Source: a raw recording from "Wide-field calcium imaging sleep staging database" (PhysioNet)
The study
The collection holds GCaMP recordings of 12 mice at 16.81 Hz, divided into 10 s epochs that the authors scored as wake, NREM sleep, REM sleep or artefact. As its name says, it is a database for sleep staging from wide-field calcium imaging.

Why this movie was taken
It is one minute of one recording among many, from mouse Ms7, picked by the compilers to include a change of state if there was one, not for what it shows; it may be uneventful. Scored states, in 10 s epochs: NREM 0-30 s, awake 30-40 s, NREM 40-60 s. No stimulus is stated. The view is the whole dorsal cortex, front apparently up; single cells are not resolved. Grey level shows processed GCaMP calcium signal: mid-grey baseline, white +1.7%, black -1.7%, with one contrast for the whole movie; black outside the brain is mask. The whole-brain mean appears to have been removed, so shared slow waves are hidden and regions can look opposed. Each of 504 frames averages 2 (about 0.12 s per frame). Enlarged 4-fold; scale not recorded.

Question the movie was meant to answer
Does the spatial pattern or timing of cortical calcium signal differ between scored states, and if so where and when?

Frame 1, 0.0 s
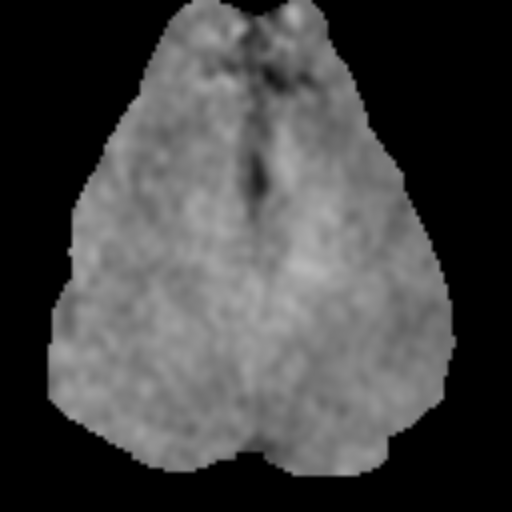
The two hemispheres of a mouse's dorsal cortex lie side by side here, with frontal and motor areas at the front, somatosensory cortex further back and to the sides, and retrosplenial and visual cortex at the back. GCaMP brightens when spiking and synaptic input raise calcium in neurons, so each patch pools many cells and their processes. In other work, cortical neurons in NREM sleep alternate between shared active and silent periods, producing slow waves that often travel across the cortex; on waking, arousal systems such as noradrenaline and acetylcholine suppress this rhythm and areas act more independently. The recording asks whether that shift changes where and when calcium rises, here around a scored awakening at 30-40 s.

The mouse is scored as in NREM, and most of the cortex sits near baseline with only fine mottling; medial cortex of one hemisphere is slightly above the other. This does not mean the neurons are silent, because a wave shared by all areas would be removed with the whole-brain mean. The strongest decreases follow the midline and a band crossing the frontal pole, where large veins run, so they probably reflect blood volume or slight brain movement rather than neuronal inhibition.

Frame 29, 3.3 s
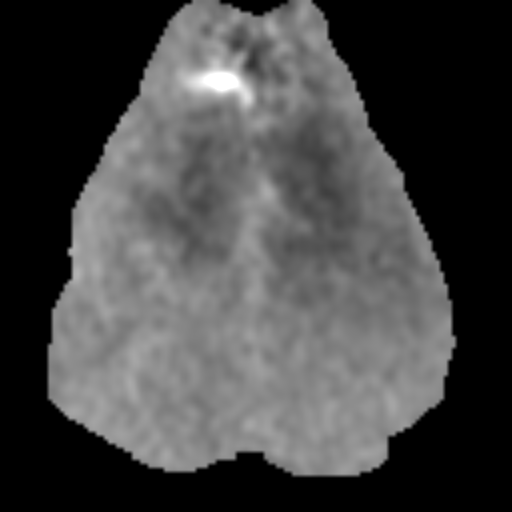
Still scored as NREM, the sleeping cortex swings between posterior and frontal areas, in pairs. Calcium in posterior somatosensory and parietal areas rises together in both hemispheres at about 2.4 s, by roughly 0.4%, and fades over half a second. Meanwhile motor and adjoining medial somatosensory cortex sinks below the brain-wide mean on both sides, reaching its lowest by 3.3 s, deeper in the hemisphere that was slightly raised at the start. A weaker frontal dip near 1 s passed within about 0.2 s into a paired parietal dip, so these drops are brief and recurring rather than a steady difference. Such timing fits slow-wave activity, with callosal connections and shared thalamic input probably coupling the two sides. Because the mean is removed, frontal neurons may have gone quiet, or simply become less active than the rest of the cortex.

The intense streak at the frontal pole is probably not a neuronal burst. It follows the large vein there, fades after about 1 s, turns dark just as the posterior areas rise, and is bright again within about 0.3 s. Vessel movement or blood-volume change could do this; so could mean removal, because a vessel without indicator would seem to darken when much of the cortex brightens.

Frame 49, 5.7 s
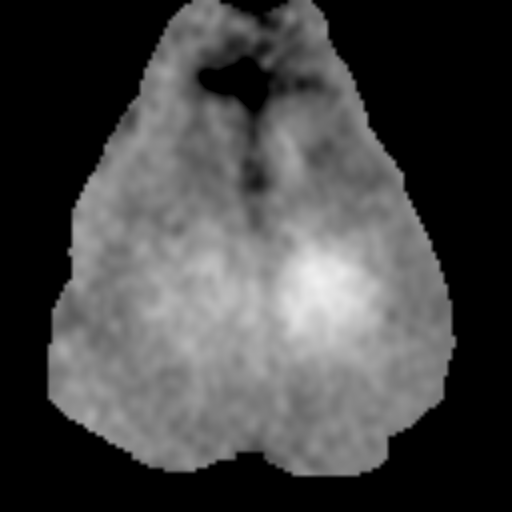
Still scored as NREM, the cortex produces an abrupt regional activation: within about 0.3 s, calcium rises in posterior medial cortex, around trunk and hindlimb somatosensory and parietal areas. The rise is strong, about 1.1%, in the hemisphere that had the deeper dip, and about half that at the mirror site, which follows roughly 0.1 s later. Before this, the frontal dip gave way at 3.6-3.9 s to a paired parietal dip while motor and lateral somatosensory cortex of the other hemisphere brightened, and a second paired parietal dip came near 5.0 s.

The patch is broad, follows no vessel and rises faster than blood flow usually changes, so it probably reflects many neurons firing together. A low phase followed by a burst is what a local slow wave would give, with callosal or shared thalamic input recruiting the other side less strongly.

The frontal vein began to darken about 0.4 s earlier and is darkest at the burst, when the anterior midline darkens too. A twitch or brief arousal could have caused both vessel and cortical signals, and the NREM score does not exclude that. Mean removal is another possibility: if much of the cortex activates, tissue or vessels with little indicator are pushed dark.

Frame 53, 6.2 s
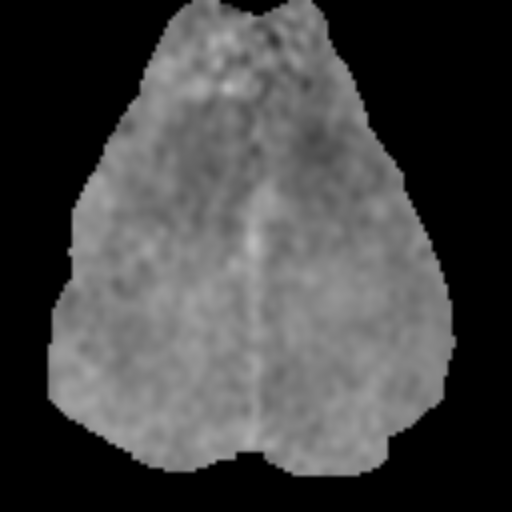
The posterior medial activation ends within about half a second: trunk and hindlimb somatosensory and parietal cortex dims where it stands, with no clear spread into neighbouring areas. The stronger side loses most of its excess by 6.0 s, when the two hemispheres look nearly matched, and only a faint patch remains there at 6.1 s. This fits a brief, local burst, after which neurons pump calcium out and the indicator releases it; the spiking itself was probably shorter than the glow.

As the patch fades, motor cortex of both hemispheres sinks below the brain-wide mean again, about 3 s after the earlier paired dip. This recurrence supports a slow fluctuation shared across the hemispheres, though mean removal still hides whether frontal neurons fell silent.

The frontal vein's dark signal recovers over the same interval, and the midline sinus then brightens further back, probably from blood-volume change or movement. A twitch or brief arousal therefore remains possible.

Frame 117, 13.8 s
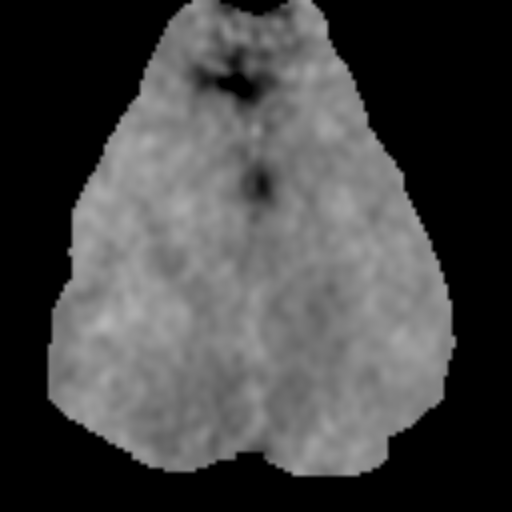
The sleeping cortex, still scored as NREM, repeats a similar order on both sides: motor cortex goes low, parietal cortex goes low, then posterior areas activate. Motor cortex is lowest near 6.7 s, a paired parietal dip follows at 7.1 s, and posterior somatosensory and parietal areas rise at 7.4-7.6 s, more strongly in the hemisphere that led at 5.7 s. Another paired parietal dip comes near 9.2 s. From 11.1 s both sides activate together, peaking near 11.4 s at up to 1%, while motor and anterior somatosensory cortex falls far below the mean. The frontal deficit outlasts the activation, staying deep until 12.5 s, and paired parietal dips follow at 13.1-13.6 s. By 13.8 s these have nearly gone, and retrosplenial and medial visual cortex is slightly low.

This alternation fits NREM slow-wave activity, with callosal and shared thalamic input probably coupling the two sides. Frontal neurons may truly be in a silent phase, but mean removal would deepen their drop whenever posterior areas fire.

The frontal vein darkens briefly with the 7.5 s rise, but it is also dark for more than a second before the 11 s rise and again at 13.8 s without one. It therefore carries a slower signal of its own, probably blood volume. The anterior sinus turns dark at 11.1 s and stays so.

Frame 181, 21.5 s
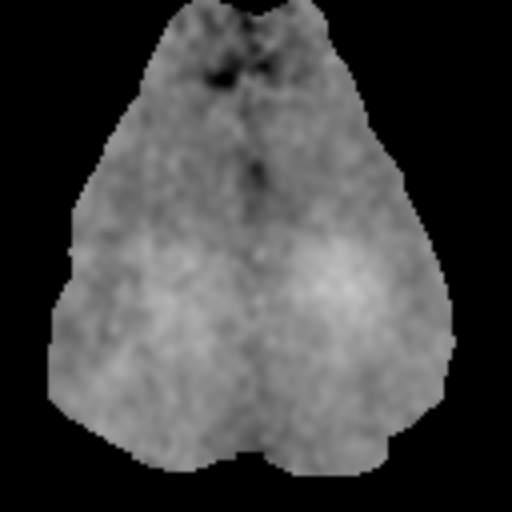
Still scored as NREM, the sleeping cortex now moves its activity between frontal and posterior areas, and between hemispheres. Motor cortex rises above the brain-wide mean on both sides near 15.1 s, with a second patch in posterior lateral somatosensory cortex of one hemisphere. A weaker motor rise at 16.4 s gives way to paired posterior activity near 17.1 s, and motor cortex then rises again at 17.7 s, stronger in the opposite hemisphere. At 19.0 s lateral somatosensory cortex of the first hemisphere is high. At 20.6 s motor and lateral somatosensory cortex rise briefly together on both sides while medial parietal cortex is low. Within 0.6 s the pattern reverses: posterior somatosensory and parietal areas activate strongly, peaking at 21.2 s and led by the hemisphere that led at 5.7 s, and by 21.5 s this is already fading with motor cortex low.

So frontal areas take their own active turns, probably as local NREM slow waves that callosal and thalamic links only partly synchronise. In other work a slow wave crosses the cortex in a fraction of a second, so this sequence is probably several events rather than one travelling wave.

The frontal vein and anterior sinus stay dark through most of this interval, whichever areas are active, so blood volume may bias the maps near them but does not by itself produce the motor turns.

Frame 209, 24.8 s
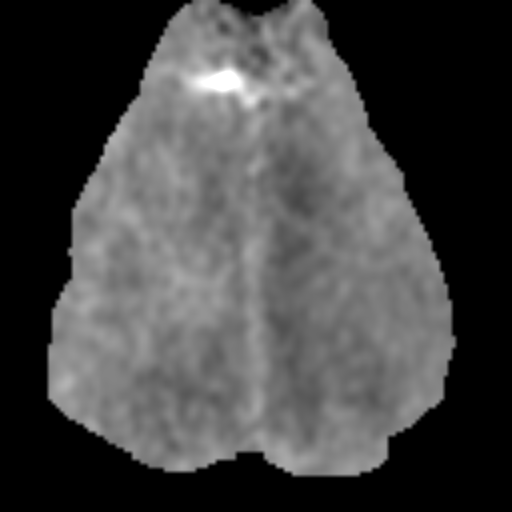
The sleeping cortex, still scored as NREM, runs through a similar sequence twice in about 3 s. Posterior somatosensory and parietal areas fade, then motor cortex falls below the brain-wide mean on both sides by 22.0 s, and from 22.1 to 23.0 s the low zone lies in parietal cortex, mainly of the hemisphere that had been more active. That same hemisphere then rebounds to a strong activation, about 1.1%, at 23.3-23.5 s, with its mirror area reaching about 0.7%. Motor cortex dips again by 24.2 s. By 24.8 s the deficit stretches along medial cortex of that hemisphere back to retrosplenial areas, with a weaker one in visual cortex of the other.

This order suggests a silent phase travelling front to back, as some slow waves do in other work. The strongest burst rises from the most depressed cortex, as expected if many neurons leave a silent phase together. Mean removal may still exaggerate both the low and the high areas.

The frontal vein brightens with both motor dips, is nearer neutral during the parietal dip, and turns intensely dark with the 23.4 s burst. Blood volume or movement may contribute, or the vessel may simply mirror brain-wide activity that mean removal has subtracted.

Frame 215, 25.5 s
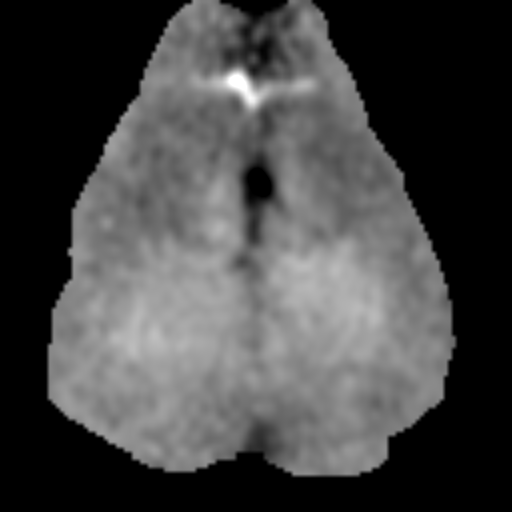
The sleeping cortex, still scored as NREM, switches from a one-sided deficit to a nearly matched activation of both hemispheres. The medial low zone fades by 25.2 s. Posterior somatosensory and parietal areas then rise on both sides from 25.3 s, peaking near 25.4 s, while lateral motor and anterior somatosensory cortex stays low. Strips of medial motor cortex beside the midline join at 25.4 s, one side more strongly. By 25.5 s the rise has softened and its rear edge reaches further toward visual cortex.

Near-simultaneous onset fits a shared active phase, probably set by callosal and thalamic links, with perhaps a slight backward spread.

The anterior midline sinus darkens focally from about 25.0 s, becoming intense and extending backward by 25.5 s, while the frontal vein flips dark and then bright. Blood-volume change or brain movement is likelier there than neuronal silence. Because this began before the cortical rise, a twitch or brief arousal could be involved, and movement may contribute to the strips beside the sinus.

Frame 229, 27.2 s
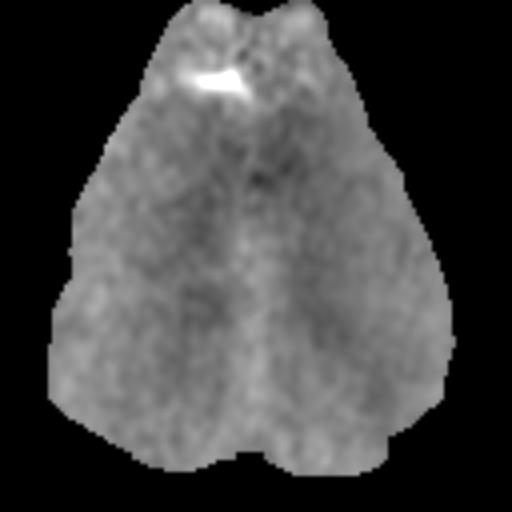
The sleeping cortex, still scored as NREM, passes from a shared posterior activation into a shared medial deficit. Calcium in posterior somatosensory and parietal areas falls back toward the brain-wide mean over about 0.6 s, with a weaker renewed rise near 25.9 s that is clearer in one hemisphere, and most of the cortex is nearly even by 26.6 s. A faint paired dip appears at 27.0 s and by 27.2 s runs from motor through medial somatosensory to parietal cortex on both sides, while lateral cortex and a strip along the posterior midline stay relatively high.

This order fits an active phase giving way to a silent one, probably coordinated by callosal and thalamic links. Frontal and parietal areas dip almost together here, so the front-to-back order suggested around 22-24 s is not a fixed rule.

The midline sinus lightens only partly at 26.1 s, then flickers strongly dark between 26.3 and 26.6 s with no parietal rise. This weakens the idea that one movement caused both, and favours a separate blood-volume or movement signal.

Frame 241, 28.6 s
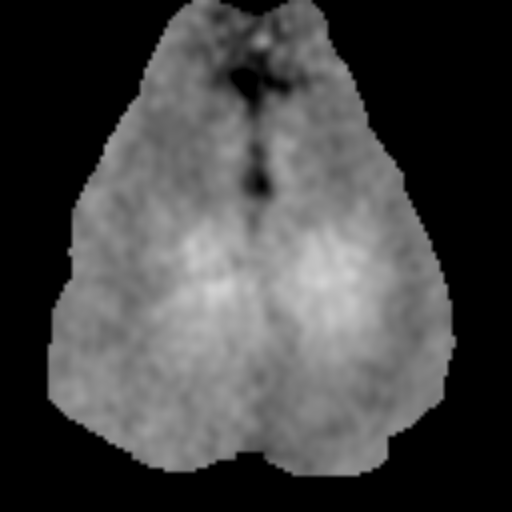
The sleeping cortex, still scored as NREM, leaves its shared medial deficit and starts another posterior activation. The paired dip weakens unevenly, returning in motor cortex on both sides at 27.7 s, and most areas are nearly even by 28.2 s. Posterior somatosensory and parietal cortex of both hemispheres then rises between 28.2 and 28.5 s. One hemisphere is stronger at first, but its mirror area climbs alongside it, less than 0.1 s behind, and at 28.45 s they reach about 0.8% and 0.6%. By 28.6 s both remain active.

So small a lag cannot be resolved well at this frame interval. It would fit callosal relay, or a thalamic drive shared by both sides.

The frontal vein turns from bright to dark and the midline sinus darkens strongly by 28.5 s, with slightly raised medial motor strips beside it, much as at 25.4 s. This repeat makes some link between the vessel and parietal signals plausible again, through movement, arousal, blood volume or the subtraction of a brain-wide rise, although the focal sinus darkening was present by 27.4 s. The pattern resembles earlier NREM events, so it does not by itself mark awakening.

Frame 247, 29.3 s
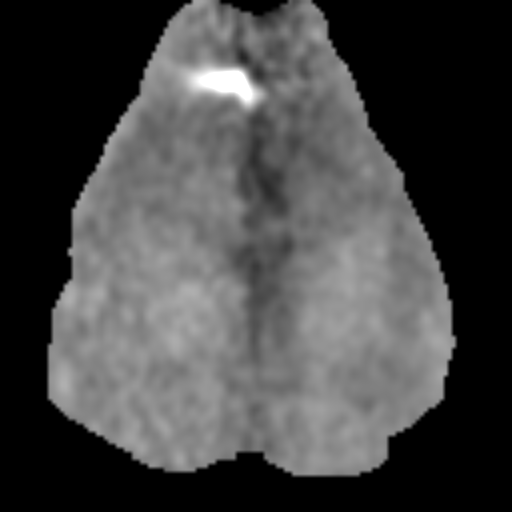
Less than a second before the epoch scored awake, the sleeping cortex renews its posterior activation and then lets it fade. Posterior somatosensory and parietal areas weaken by 28.7 s, then rise again to a second peak at 28.9-29.0 s. This peak is more evenly matched between hemispheres and reaches further toward visual cortex, while motor cortex is low on both sides. By 29.3 s only a weak excess remains, and medial cortex beside the midline is low from motor to retrosplenial areas. This could be two closely spaced active phases followed by a medial silent one.

Blood vessels complicate that reading. At 28.9-29.0 s the sinus darkens along its length and side veins stand out, and by 29.3 s the frontal vein has turned intensely bright on one side. The onset is fast for blood volume, so movement may be involved and may inflate the second peak. Alternatively, a rise shared by most of the cortex would make every vessel look dark once the mean is subtracted. The posterior sinus, however, stays dark after the parietal excess has faded, so part of its signal is slower and probably vascular. A twitch or beginning arousal is possible, but the signal alone cannot establish waking.

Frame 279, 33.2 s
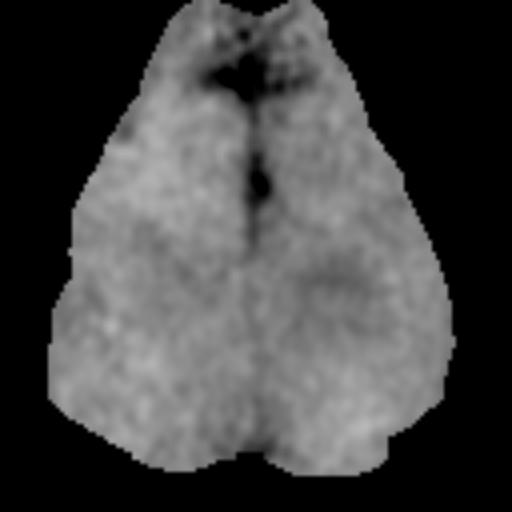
Across the boundary into the epoch scored awake, the cortex makes one more modest posterior activation and then settles into weaker, patchier regional differences. Motor and medial somatosensory cortex stays low at 29.5-29.9 s, more deeply in one hemisphere. Posterior somatosensory and parietal areas then rise on both sides at 30.1-30.4 s, by about 0.4%, with motor cortex still low, and most areas are nearly even from 30.6 to 31.2 s. At 31.4-31.6 s motor and lateral somatosensory cortex of the hemisphere with the deeper deficit brightens as one strip, and at 32.6-32.9 s lateral posterior cortex of the other hemisphere does. By 33.2 s motor cortex is modestly raised, more in that second hemisphere.

This flattening fits arousal inputs suppressing slow waves, and the motor rise could accompany movement, but neither is measured. The 30.1 s event resembles those of scored NREM, so the change is not abrupt at the scoring boundary, and similar quiet moments and motor rises occurred in NREM.

The frontal vein is bright from 29.2 to 31.7 s and dark by 32.1 s. The anterior sinus is dark from 30.1 s. These changes outlast individual cortical events, so blood-volume change or brain displacement around waking probably explains them better than neuronal activity.

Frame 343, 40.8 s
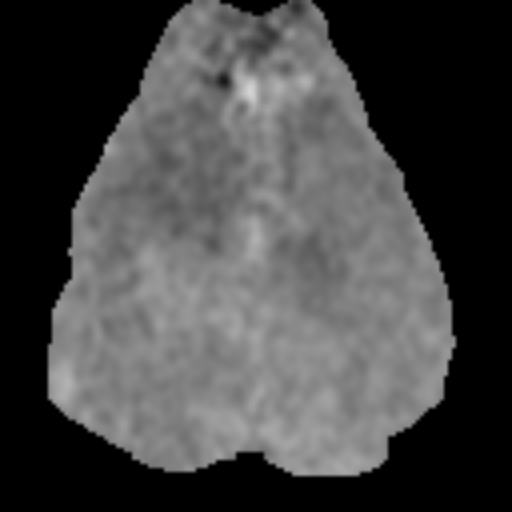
Through the rest of the epoch scored awake, the cortex still produces paired motor and posterior events, and scoring returns to NREM during a strong one. Motor cortex of both hemispheres rises to about 0.6% near 33.7 s, the largest matched motor rise so far, with parietal cortex joining. Areas are nearly even from 34.3 to 36 s. Posterior somatosensory and parietal cortex rises on both sides at 36.6 s, by about 0.5%, and dips on both sides at 37.5-37.9 s while motor cortex is slightly raised. Small motor rises with paired parietal low spots follow at 38.6-39.2 s. At 39.9-40.0 s, on the scoring boundary, posterior areas activate strongly on both sides, about 0.65%, while motor cortex falls. That frontal deficit lingers until 40.8 s, deeper in the hemisphere where motor cortex was raised at 33.2 s.

In other work motor cortex is relatively more active in waking, and facial movement raises motor and somatosensory calcium (PMC9653484), so the 33.7 s rise could accompany movement, which was not measured. Posterior events within scored wake stay at or below about 0.5%, as arousal inputs might cause, but they are not abolished. A 10 s score cannot place the change of state exactly, so the 40.0 s activation may belong to returning sleep.

The frontal vein is dark for most of this time, nearly neutral around 37.3 s and darkest at 39-40 s, then largely recovers by 40.8 s, probably from blood-volume change or movement linked to state.

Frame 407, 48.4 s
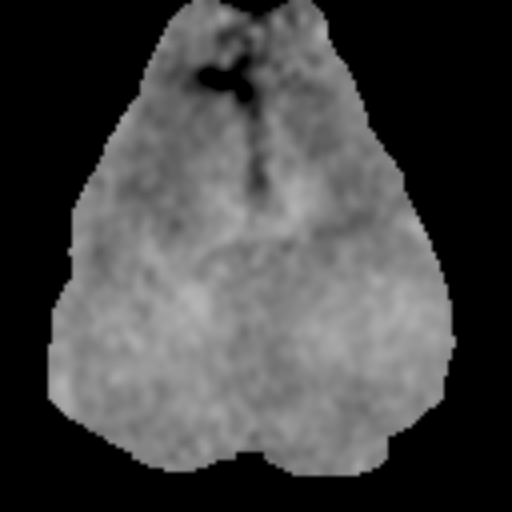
Back in scored NREM, the cortex continues with strong posterior activations and adds a matched motor turn. Medial parietal areas are low on both sides at 41.8-42.6 s. Posterior somatosensory and parietal cortex then activates, first at 42.9 s in the hemisphere that led at 5.7 s and, 0.1-0.2 s later, in the other; both are strong at 43.2 s. At 44.4-44.6 s a modest excess lies in lateral motor and anterior somatosensory cortex on both sides. Motor cortex of both hemispheres rises to about 0.55% at 46.5 s while posterior cortex is low, and within 0.4 s posterior cortex of the leading hemisphere activates strongly, its mirror area weakly. At 48.2 s the other hemisphere's posterior cortex is the stronger, with raised strips beside the anterior midline, and by 48.4 s this is fading.

This fits slow-wave activity, in which one hemisphere can start or dominate before callosal or thalamic links recruit the other. The switch from motor to parietal activity at 46.5-46.9 s could be a wave passing back, or two local events.

The sinus is focally dark with parietal cortex low and then high, so the two signals are separable. The frontal vein darkens briefly with the 43.1 s activation, is otherwise bright until 46.7 s, and is intensely dark from about 47.6 s, probably through blood volume or movement, which may contribute to the strips beside the sinus.

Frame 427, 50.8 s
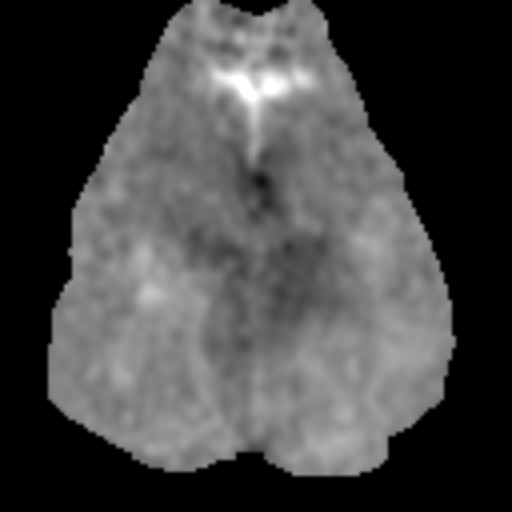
The cortex, scored as NREM, completes a cycle of one-sided deficit, shared activation and medial deficit in about 2 s. Medial parietal and somatosensory cortex of one hemisphere is low at 48.8-49.3 s while its counterpart stays near the mean. By 49.6 s posterior somatosensory and parietal areas are active on both sides, and at 50.0 s the activation is strong and nearly matched, with lateral motor and anterior somatosensory cortex low. It weakens by 50.5 s, and by 50.8 s medial parietal and retrosplenial cortex is low on both sides, deeper where the first dip lay, while lateral cortex stays slightly high.

This repeats the one-sided dip and shared rise of 24.8-25.5 s, so one hemisphere can probably enter a silent phase alone before callosal or thalamic drive recruits both.

The midline sinus is not dark at the 50.0 s peak and darkens focally only afterwards, so sinus darkening is not required for strong activation. The frontal vein turns from dark to intensely bright between 50.0 and 50.8 s, probably through blood volume or movement.

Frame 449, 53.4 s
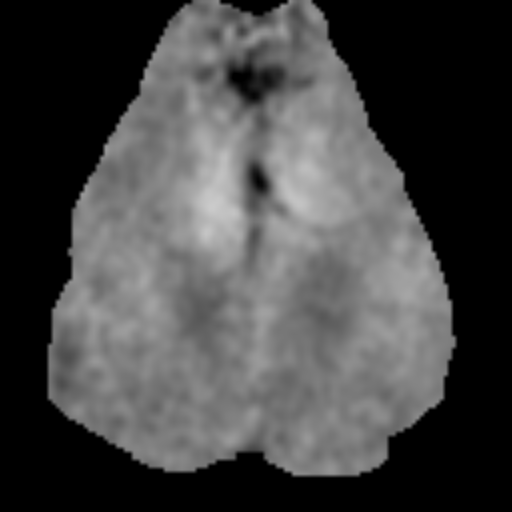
The cortex, still scored as NREM, lets its medial deficit settle into parietal areas and then activates motor cortex on both sides. The deficit fades first in motor cortex; by 52.1 s it remains as paired low zones in posterior somatosensory and parietal areas, and by 53.0 s most areas are nearly even. Between 53.0 and 53.4 s, medial motor and adjoining anterior somatosensory cortex rises together in both hemispheres, while parietal cortex is low again.

The broad, matched rise in under half a second fits a frontal active phase shared through callosal or thalamic links, with posterior areas silent or simply less active. It reverses the arrangement at 50.0 s and resembles the motor rise at 15.1 s, so frontal turns recur after the scored awakening.

The frontal vein changes from bright to intensely dark and was partly dark by 52.6 s, before the motor rise. It also darkened at 15.1 s, so blood volume or movement may contribute, although the motor patches extend well beyond the vessels.

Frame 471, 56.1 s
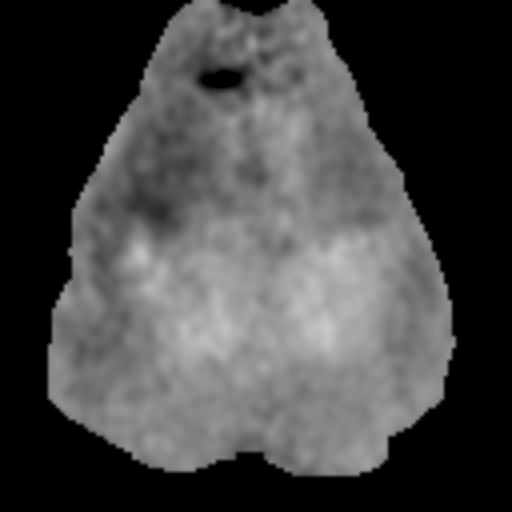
The cortex, still scored as NREM, alternates motor and somatosensory activity for about 2 s before posterior medial areas take over. The motor rise fades by 53.7 s, when parietal cortex is briefly raised. Lateral somatosensory cortex of one hemisphere then brightens at 54.1 s, and motor cortex rises again at 54.3-54.5 s, more strongly on that side. After a lull at 54.6 s, motor cortex of both hemispheres rises at 54.9 s and again at 55.2-55.4 s, as strongly as at 53.4 s, together with paired lateral somatosensory patches, probably in the whisker area. One lateral patch outlasts the other. Between 55.6 and 55.8 s posterior somatosensory and parietal areas activate strongly on both sides, and lateral motor and anterior somatosensory cortex falls low, deeper in the hemisphere with the lasting patch. By 56.1 s the activation is weakening.

In other work whisker sensory and motor areas often activate together, so the 54.9-55.4 s pattern could be repeated local active phases along that pathway, or a whisker twitch, which was not measured. The sequence spans over 2 s, so it is probably several events.

The frontal vein and anterior sinus are dark at the 55.2 s rise and at the 55.8 s posterior peak, so vessel signals accompany both patterns here and do not distinguish them.

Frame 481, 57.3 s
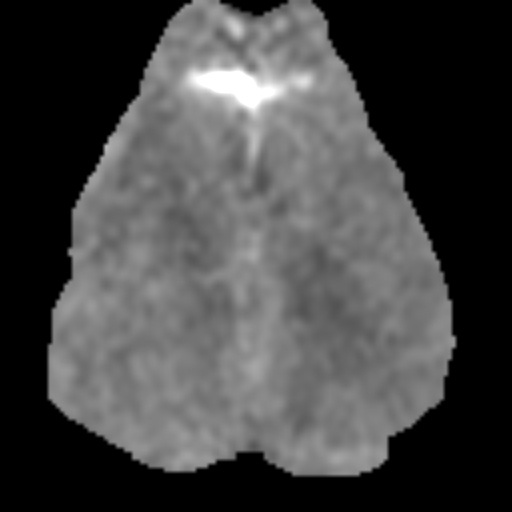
The cortex, still scored as NREM, ends its posterior activation and passes into a deficit that moves from motor toward parietal areas. Posterior somatosensory and parietal cortex fades on both sides between 56.3 and 56.7 s, leaving a small lateral somatosensory patch in the hemisphere with the deeper frontal deficit. Motor cortex is low on both sides at 56.9-57.0 s; by 57.3 s that low has weakened, and parietal cortex is low mainly in the opposite hemisphere, while a strip along the posterior midline stays slightly high.

This resembles the order at 22.1-22.5 s, so a silent phase probably sometimes travels front to back, though not always, as 27.2 s showed. Mean removal could imitate part of it.

The frontal vein flips from intensely dark to bright by 56.4 s and stays bright, joined by the anterior sinus. Similar reversals followed the activations at 29.0 and 50.0 s, so movement or blood volume may be loosely linked to these events.

